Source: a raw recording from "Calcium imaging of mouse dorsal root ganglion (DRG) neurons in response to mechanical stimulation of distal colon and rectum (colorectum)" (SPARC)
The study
The authors use mouse colorectum kept connected to its dorsal root ganglia (DRGs) ex vivo in warm Krebs solution, stimulate the colorectum mechanically and then chemically, and image the ganglia to characterise the sensory neurons that serve it and map where they lie.

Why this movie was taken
It is one of many recordings collected to test individual DRG neurons for responses to colorectal stimuli. It shows the L6 ganglion of mouse 20201008 (saline group; sex and age not given). VGLUT2 sensory neurons express the calcium sensor GCaMP6f (brighter when calcium rises). The stimulus, read from the file name, is graded colorectal distension (steps from 15 to 60 mmHg); onset times are not recorded. Only a small share of a ganglion's neurons serve the colon. Left: widefield fluorescence, reduced in size. Right: the same field, aligned by the preparers, showing each spot's rise over its baseline relative to its surroundings (black none, white 9%), lightly smoothed. The right panel hides field-wide changes; focus shifts, movement or debris can light it up, and rings or crescents are probably dust. The 175 frames are one in 7 of 1225, so brief events can be missed. There are no time stamps (complete recordings of this series last about 30 to 35 s), and the scale is unknown. Nobody chose this recording for its content; it may be uneventful.

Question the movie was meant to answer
Do any neurons in this ganglion change their calcium signal during colorectal distension, and if so which, when and for how long?

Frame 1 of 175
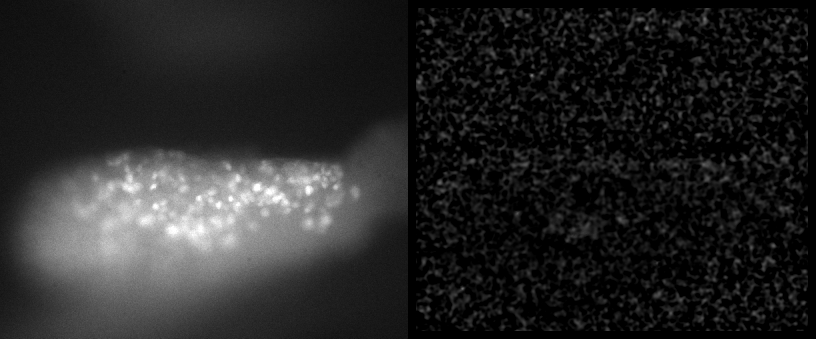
The L6 dorsal root ganglion houses the cell bodies of sensory neurons whose axons run out to pelvic organs, skin and muscle and inward to the spinal cord. In mice, L6 and S1 ganglia are known to supply the colorectum through the pelvic nerve. Distension stretches the gut wall, opens mechanically gated channels in the afferent endings and triggers spikes; when these reach the soma, voltage-gated calcium channels open and GCaMP6f brightens. Graded pressure should therefore separate low-threshold stretch sensors from high-threshold, probably nociceptive ones, with only a few somata expected to respond.

At this moment the ganglion appears to be at rest. Many VGLUT2 neurons are resolved as round, packed somata along its upper part, while the rest blurs into haze, probably from cells lying deeper or out of focus. Their differing brightness reflects reporter level, resting calcium and depth, so a bright cell is not necessarily a firing one. No neuron rises clearly above its baseline: the change map is as grainy over the ganglion as over empty bath. One faint, diffuse patch overlies the crowded lower somata, but it lacks a cell's outline and could be a slight focus shift. Whether distension has begun cannot be told.

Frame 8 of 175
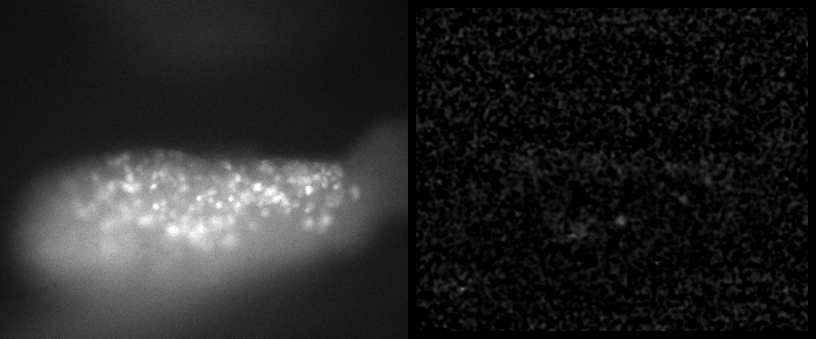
The ganglion stays essentially quiet, with no neuron showing the sharp rise and slower decay that a burst of spikes would give in GCaMP6f. The best candidate is a compact, roughly soma-sized spot just beside the diffuse patch, at the lower edge of the crowded somata. It is only slightly above baseline and roughly steady over these frames, and a trace of it was already present at the start, so it became clearer mainly because the graininess dropped. If it is a neuron, its calcium was probably already a little raised, from ongoing firing or slow recovery after earlier activity. A slight focus change at the edge of a bright cell could look the same.

A second faint patch among the somata near the narrow end brightens early and fades within a few frames, too weakly to be called a transient. The diffuse patch persists without resolving into cells, which still favours focus or movement. Nothing yet can be tied to distension.

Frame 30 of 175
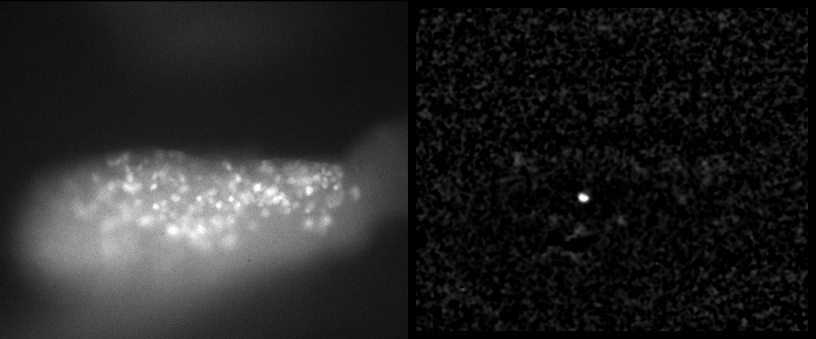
One neuron in the middle of the packed somata now fires, the first convincing response in this ganglion. It is at baseline at frame 23, a weak soma-sized spot by frame 25 and at the 9% ceiling of the map by frame 30, where its own fluorescence is about a fifth above rest. If the recording has the usual length, that climb takes about a second. Single spikes in such ganglia usually add little more than 3% (PMC6513768), so this is probably a train of spikes summing in the soma. Its neighbours stay flat, as expected if few cells serve the colon.

About half a second before it, at frames 21 to 22, the narrow end of the ganglion shifts very slightly relative to the broad end and then stays shifted through frame 30. A bright streak beside a dark band along the lower somata appears with this shift, which supports the earlier movement reading of the diffuse patch. The streak fades while the compact spot grows, so movement alone is a poor explanation for the neuron. Distension may have caused both, by tugging the preparation and stretching the gut, but this is a guess. The earlier candidate beside the patch has weakened, so sustained firing there looks less likely.

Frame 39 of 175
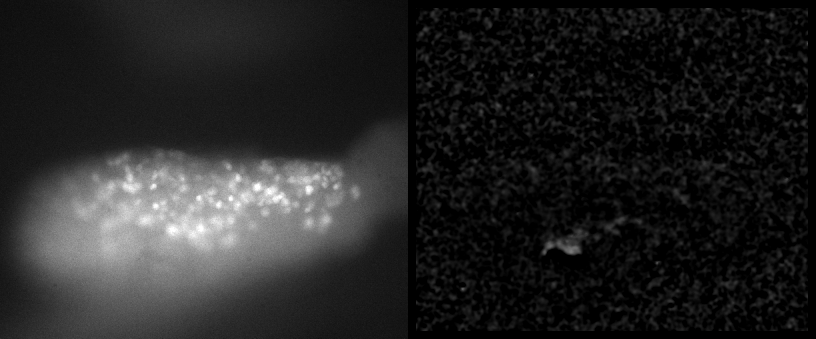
The neuron has stopped firing, or slowed sharply, and is clearing its calcium. The soma stays at or near the map's ceiling through frame 33, dims steadily from 35 to 37 and is lost in the grain by 39. At the usual recording length, that fall takes about a second and the whole transient two to three. Such a decay fits a short spike train followed by calcium being pumped out of the cell and into stores, with GCaMP6f's own unbinding adding some lag. If pressure was still held, the neuron adapts quickly; a brief stimulus or spontaneous burst would look the same. No other neuron joins it.

The ganglion moves back as the neuron goes quiet: the slight shift of its narrow end eases from frame 37 and is gone by 39, while a bright, irregular patch with a dark edge grows along the lower somata. The patch strengthens without the neuron, so the signal in the soma is a real calcium transient and not the movement itself. The neuron began firing just after the shift started and was already dimming a little before it ended. This leaves open the guess that one pull on the gut both moved the ganglion and excited the cell.

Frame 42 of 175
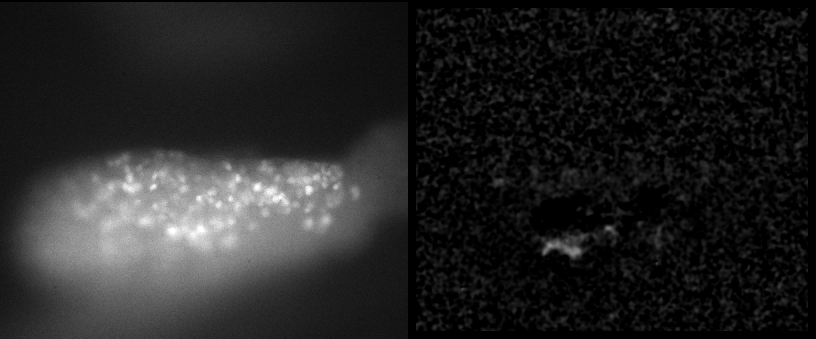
The ganglion is probably being nudged or refocused here, with no convincing new firing among its neurons. The patch along the lower somata weakens by frame 40, then returns by 42 with its dark partner on the opposite side: the dark band lay beneath the patch at 39 and now lies above it, among the packed somata. Calcium entering a group of neurons would not make the neighbouring dip switch sides, whereas tissue moving back the other way or tilting through focus could, within roughly half a second at the usual recording length. Gut contraction, distension pulling on the attached nerve, or bath flow could each do this; the frames cannot say which.

A compact spot at the patch's upper end sharpens at 41 to 42. It is roughly soma-sized, but it rises with the shift, so it is only a weak candidate. The neuron that fired earlier shows no second transient, though small responses inside the dark area could be hidden.

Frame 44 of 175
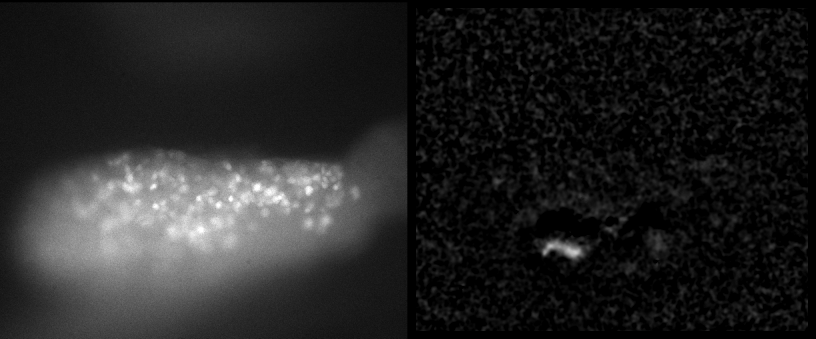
The ganglion is still shifting or tilting through focus, and no neuron shows a convincing new calcium rise. The patch along the lower somata brightens through frame 43 and holds at 44 with its bent, many-cell outline. The lower somata themselves blur between 42 and 43, while those along the upper edge stay comparatively crisp. Defocus spreads a cell's light into its surroundings without any calcium change, so this part of the ganglion has probably moved in depth, as in a slight roll. A fainter diffuse patch toward the narrow end has the same layout, dark above and bright below, which fits one tissue movement affecting both places better than two groups of neurons firing.

The compact spot at the patch's upper end fades and breaks into flecks, so it no longer counts as a candidate response. The neuron that fired earlier shows no clear second transient. What moves the ganglion, and whether pressure is rising, cannot be told.

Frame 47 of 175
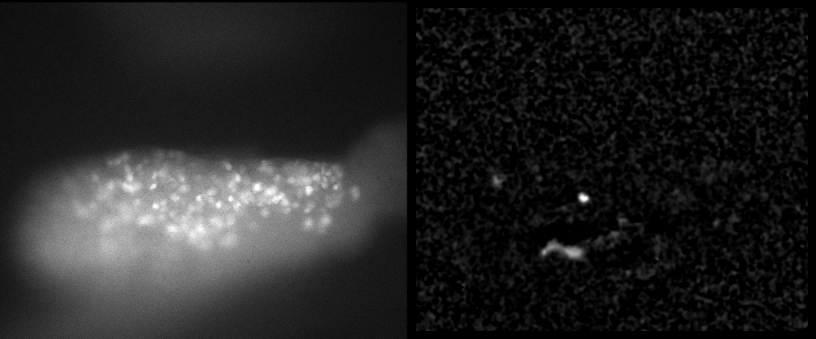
The neuron in the middle of the packed somata that responded earlier is firing again: the bright spot falls on the same soma, to within a small fraction of its width. It is at or barely above baseline at frame 44, faintly raised at 45, bright at 46 and near the map's ceiling by 47. At the usual recording length that climb takes about half a second, as expected if a spike burst opens calcium channels faster than the soma can clear the calcium. The spot is compact, has no dark partner of its own, and rises while the shift-related patch below holds or dims slightly, so movement explains it poorly.

This cell therefore recovered within a few seconds and can fire in repeated bursts. Its rise begins about half a second after the ganglion shifted at frames 42 to 43, and the tissue stays shifted as it fires. The first burst also began soon after a shift, so a new pressure step pulling on the gut is a natural explanation, but a gut contraction or spontaneous activity could each do this.

A fainter spot toward the broad end strengthens over the same frames. It could be a second, weaker responder, but is only a candidate so far.

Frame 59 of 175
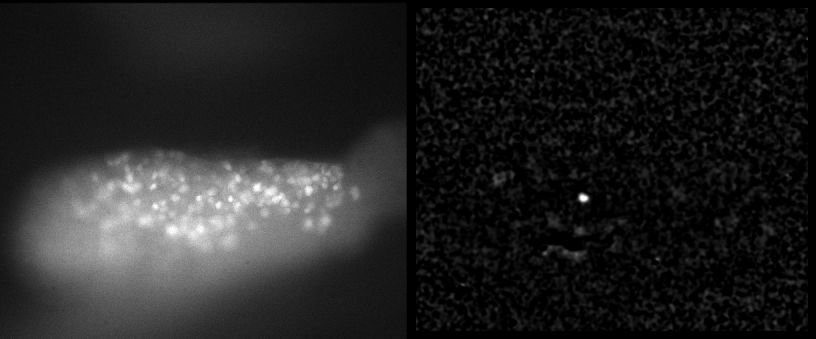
The neuron in the middle of the packed somata keeps firing rather than giving a single burst. It stays at or near the map's ceiling from frame 47 to 59, about two seconds at the usual recording length. The earlier transient faded in roughly half that time, so continued spikes are probably replacing the calcium the soma clears. The rate is not constant: its own fluorescence peaks near 51, about a quarter above rest, eases by roughly a third by 54 and partly holds there, a change the map's ceiling largely hides. Rapid adaptation now looks a poorer explanation for the cell's short first response. Pelvic muscular afferents are known to adapt slowly during maintained distension (PMC6288476), which would fit, but pressure is unknown here.

The ganglion stays shifted throughout: its narrow end holds the slight displacement it took up at 42 to 43. The patch along the lower somata nevertheless fades steadily as those somata come back into focus, and the neuron holds, which further separates firing from refocusing. The fainter spot toward the broad end peaks around 50 to 51, then sinks to a weak, ragged trace. It could be a brief response in a deeper, blurred neuron or residual refocusing, so it remains only a candidate.

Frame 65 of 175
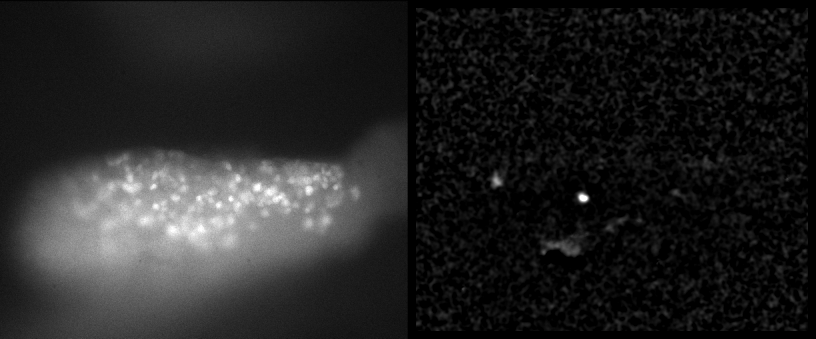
The neuron in the middle of the packed somata keeps firing: its soma stays at or near the map's ceiling, so raised calcium has now lasted more than three seconds at the usual recording length. This strengthens the case for a sustained drive, such as held gut stretch, over a single burst, though spontaneous firing remains possible without a pressure trace.

The candidate toward the broad end strengthens as a possible second responder. Its weak, ragged trace contracts into a compact spot and brightens most from frame 63 to 65, without a clear dark partner. Renewed spikes in a blurred, deeper neuron could do this, more weakly or with more haze diluting the signal.

At 65 the ganglion begins to spring back. The displacement of its narrow end, held since about 43 for some four to five seconds, more than halves in one step, and the patch along the lower somata, which had faded until 63, returns with its dark band below instead of above. A pull on the attached gut being released would do this. The candidate's rise begins slightly earlier, but refocusing could still explain part of it.

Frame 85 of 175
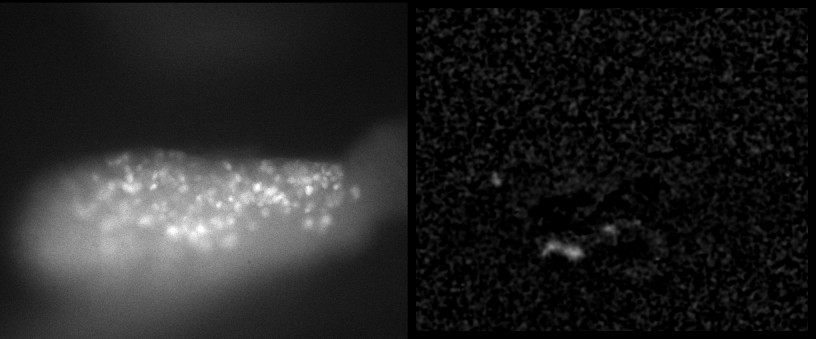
The neuron in the middle of the packed somata has stopped firing, or nearly so, and has cleared its calcium. It begins to dim at frame 66, directly after the ganglion sprang back at 65, is clearly weaker by 68 and is lost in the grain by 72, about a second at the usual recording length and much like its first decay. Calcium had been raised for about five seconds, nearly as long as the tissue was held displaced. Firing that starts soon after the tissue is pulled and stops on its release is what a slowly adapting stretch afferent would give, although pressure itself is not recorded. The soma then stays flat through 82 with no dark area over it.

The candidate toward the broad end is now a probable second responder. It stays raised through 78, with small rises near 71 and 76, even as the shift-related patch nearly vanishes at 68 and the ganglion rests, then weakens by 85. Outlasting the first neuron suggests longer firing or slower calcium clearance, though a local focus change is not excluded.

By 85 the ganglion moves again: the middle somata lose contrast while the lower ones stay sharp, and the patch returns with its dark band above, as just before the second response. The compact spot beside the patch again rises with the shift, so it probably reflects movement.

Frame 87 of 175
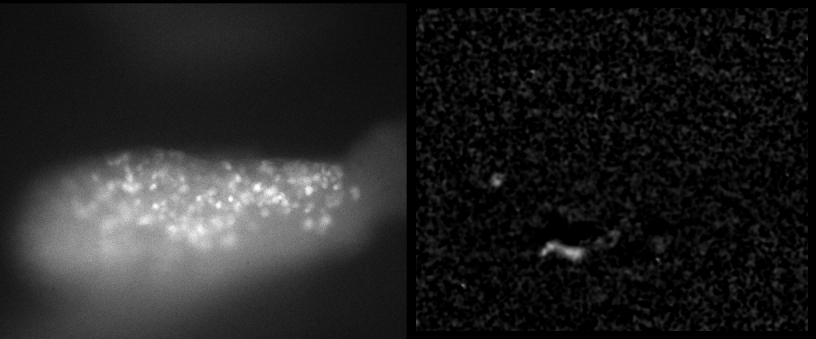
The ganglion is shifting and refocusing again, and no new neuron convincingly fires. Between frames 85 and 86, within about 0.2 s at the usual recording length, the lower somata lose their sharp outlines while many in the middle and upper rows become crisper. That trade-off fits the plane of focus moving from one layer of cells to another, not calcium entering a group of neurons. The narrow end takes up a slight displacement in the same step and holds it at 87, much as before the second burst.

The patch along the lower somata strengthens slightly and then holds, while its dark band shrinks toward its upper edge. The compact spot beside it breaks into a faint streak by 87, as expected from movement. The retreating band uncovers no new transient in the mid-ganglion neuron.

The probable second responder toward the broad end stays raised, slightly rounder and clearer. This favours continued firing or slow calcium clearance, but the gain is too small, and too close to the focus change, to count as a new burst.

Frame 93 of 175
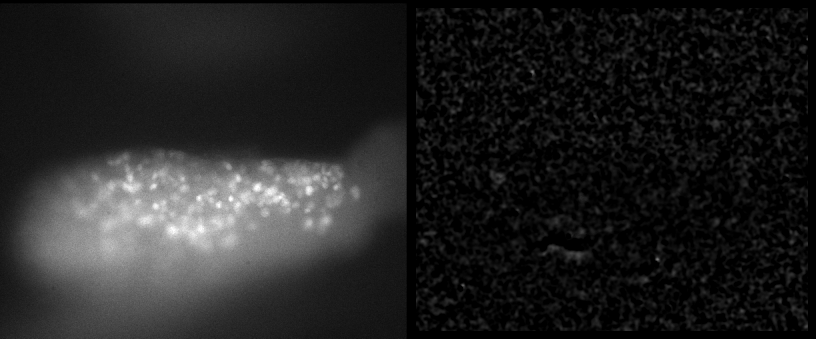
The probable second responder is going quiet while the ganglion stays slightly displaced, and no neuron clearly starts to fire. The cell toward the broad end dims gradually from frame 87 to a weak, broken outline by 93, about a second at the usual recording length. Spiking that has slowed or stopped, with calcium still being pumped out, would produce this fall, and would mean the small gain at 87 was not the start of a new burst.

The narrow end holds its displacement through 93, so the cell is not dimming because the tissue is returning to rest. The lower somata do regain focus over the first of these frames, and the patch along them fades while its dark band shrinks to a thin strip. Refocusing could therefore account for part of the cell's late signal, although the cell earlier held while the patch vanished.

The mid-ganglion neuron shows at most a trace at 92 to 93, close to the grain. A held shift was accompanied by strong firing before, but more than a second of this one has passed without a clear burst.

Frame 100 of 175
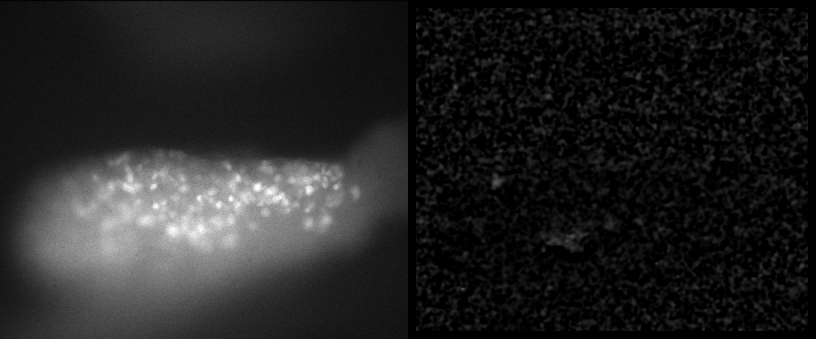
The probable second responder, toward the broad end of the ganglion, appears to fire again, so its quieting at frame 93 was only a pause. Its soma is still a weak, broken outline at 95, becomes a compact spot by 97, is brightest around 98 and dims slightly by 100. At the usual recording length, that rise takes about half a second, as a short spike burst adding calcium would give. The cell stays well below the map's ceiling, perhaps because haze dilutes its signal.

The mid-ganglion neuron also rises weakly. A small spot on the same soma that fired earlier appears at 96, is clear at 97 and 98, and has nearly gone by 99, reaching only two to three percent in the map. That size fits one or a few spikes, since single spikes in such ganglia usually add just over 3% (PMC6513768), far from its earlier trains.

The ganglion springs back at 98, ending a displacement held since 86, and by 100 the dark band lies below the patch. Both cells begin to rise one or two frames before this, which favours firing, but refocusing could contribute, and the mid-ganglion signal falls as the tissue is released.

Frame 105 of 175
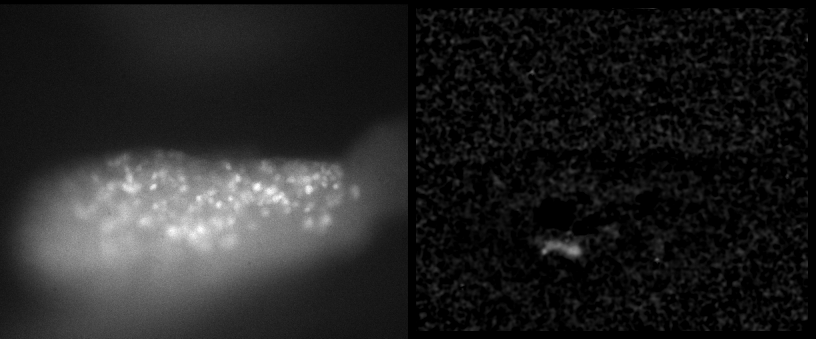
The probable second responder, toward the broad end, has probably slowed or stopped firing again. Its soma fades gradually from its peak near frame 98, is still faintly compact at 102 to 104 and is almost lost in the grain by 105 to 106, more than a second at the usual recording length. Calcium clearance after a short spike burst would produce this fall. Most of it happens while the ganglion is at rest and the shift-related patch is weak, which favours a real decline, although the last part coincides with new movement and could include refocusing.

The ganglion starts to shift again, abruptly: the dark band moves from below the patch to above it from 104, and at 105 the narrow end jolts, the patch is bright and several cells wide, and the middle somata, and less clearly others, lose contrast. This repeats the pattern at 42 and 85. A strong burst in the mid-ganglion neuron followed the first of those shifts within about half a second, but the second was followed only by a weak rise some two seconds later, so a shift alone does not predict how hard it fires. That neuron has not risen here, though a small response within the dark area could be hidden.

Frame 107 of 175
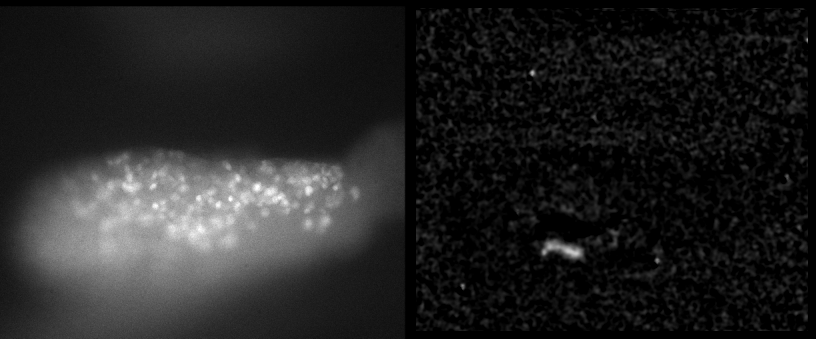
The ganglion is pulled into its largest displacement so far, and none of its neurons convincingly starts to fire. The lower somata lose focus further between frames 105 and 106, within about 0.2 s at the usual recording length, while the middle and upper rows stay or become crisp. The narrow end shifts about twice as far as at 43 or 86, though still by less than a tenth of a soma's width, and holds at 107. The patch along the lower somata brightens with the blur, then roughly holds, and its dark band flattens towards it, much as at 85 to 87. Specks over the empty bath brighten at the same step, probably fixed dust unmasked as the alignment follows the moving tissue, which further supports displacement over calcium entry. A stronger pull from a more distended gut would do this, but no pressure trace confirms it.

The retreating dark band uncovers no transient in the mid-ganglion neuron, and the probable second responder toward the broad end sinks into the grain. A small spot beside the patch stretches into a ragged streak, as before, so it is not a new responder.

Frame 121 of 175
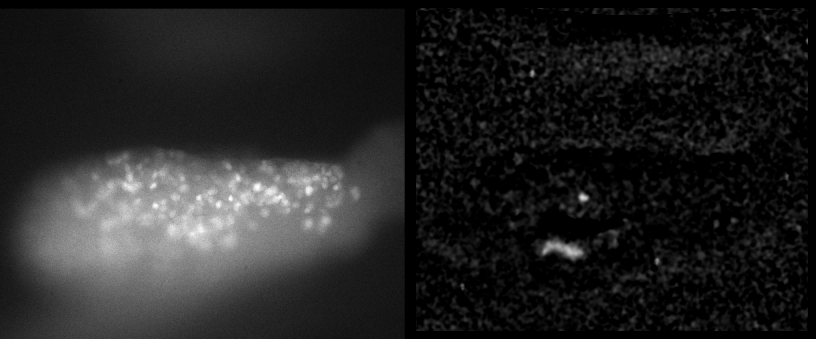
The neuron in the middle of the packed somata, the same one that responded before, is firing again, with a varying rate. Its soma is near baseline through frame 109, faint at 112, bright by 114 and at or near the map's ceiling at 116, so calcium climbs over about a second at the usual recording length. It then dims by roughly two fifths by 120 and recovers part of this by 121. Firing that slackened long enough for some calcium to be cleared, then resumed, would produce this; its second episode eased in a similar way after its peak.

The ganglion stays displaced throughout, and the displacement grows a little further, while the patch and its dark band hold nearly steady. The rise and fall in the soma therefore do not follow movement. Firing starts about a second after the shift at 105 to 106, so the link between shifts and firing becomes more plausible: a pressure step or gut contraction might move the tissue and excite this afferent. The delay is longer than before, although this shift is the largest, and pressure is unknown. The probable second responder toward the broad end shows no clear renewed rise.

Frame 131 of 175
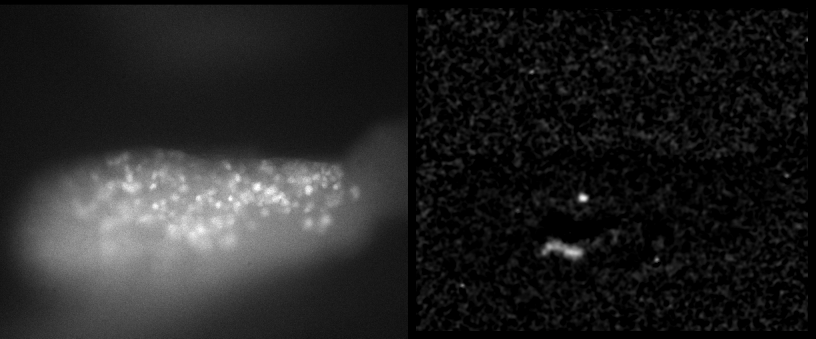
The neuron in the middle of the packed somata keeps firing, so the recovery at frame 121 led into sustained activity. Its soma stays compact and well above baseline, strongest around 125 to 126, weaker at 128 and near the map's ceiling again by 130 to 131. Raised calcium has now lasted nearly four seconds at the usual recording length. Continued spikes are probably replacing what the soma clears, and the dips, a few times larger than the cell's resting flicker, probably reflect an uneven firing rate. This third episode resembles the long second one and again fits a held stimulus, without proving it.

The ganglion springs back at 130 to 131: its narrow end, displaced for about five seconds since 106, regains most of its position in two frames. A fixed speck over the bath fades with this return. So does the last of a faint, broad spot at the ganglion's upper edge, toward its broad end, which was present only while the tissue was displaced and is therefore a poor candidate for a responder. The neuron stays bright through the same step, which supports real calcium and shows that its firing does not stop at once with the release, unlike at 65. The patch along the lower somata thins only a little so far.

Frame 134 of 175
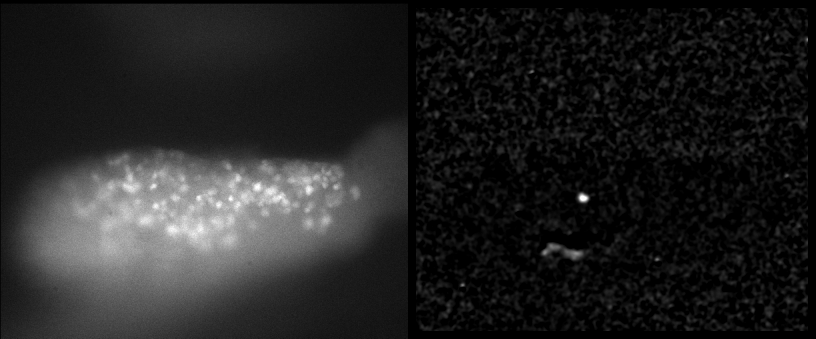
The neuron in the middle of the packed somata is still firing after the ganglion has been released, and its calcium climbs a little further, so its spike rate has more likely recovered than run down. Its spot goes from just under the map's ceiling at frame 131 to a wider core at the ceiling by 133 to 134. The soma itself need not have grown, because a stronger signal pushes more of its blurred outline to the limit. Calcium has now been raised for about four seconds at the usual recording length, approaching the long second episode.

Meanwhile the lower somata regain focus: the patch along them dims and the dark band shrinks toward it, completing the return begun at 130 to 131. Firing and movement again part ways, although slight refocusing could add to the neuron's small gain. At 65 the cell fell silent on the tissue's return. Its persistence now could mean that the gut is still stretched without pulling on the ganglion, that the afferent fires on after a stronger stimulus, or that it fires spontaneously. The probable second responder toward the broad end stays in the grain, and no other neuron joins in.

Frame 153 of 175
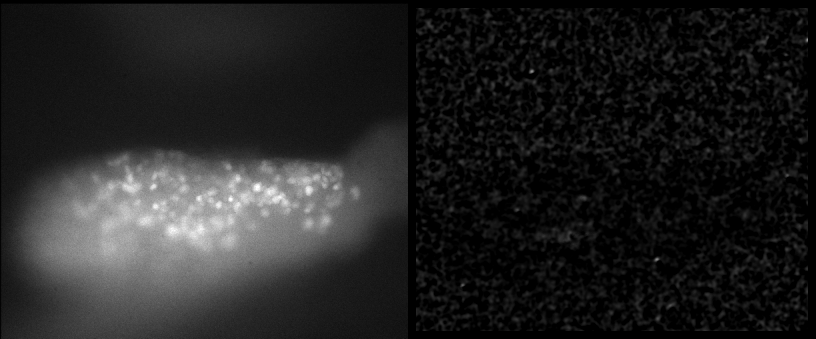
The neuron in the middle of the packed somata drops to a lower, uneven firing rate and then nearly stops. Its signal is at the map's ceiling through frame 137 and falls to about a third of it by 141 to 142. It then rises and falls twice, peaking near 144 at about half the ceiling and near 149 at about two thirds, before sinking to a faint trace at 153. The peaks are about a second apart at the usual recording length. Single spikes in such ganglia usually add a little over 3% and clear in one to two seconds (PMC6513768), so each small rise may be only one or a few spikes, added before the last had cleared. Sparse firing, rather than slow clearance, therefore keeps the calcium up. Afferent discharge running down after a strong stimulus could slow it this way; so could spontaneous low-rate firing.

This third episode lasts about eight seconds, the longest so far, and outlives the ganglion's return at 131 by some four seconds. The patch along the lower somata fades by 140 and is gone by 141, so refocusing may add to the first drop, but the later rises come with the ganglion at rest and are strong evidence for real calcium. No other neuron convincingly joins in, including the probable responder toward the broad end.

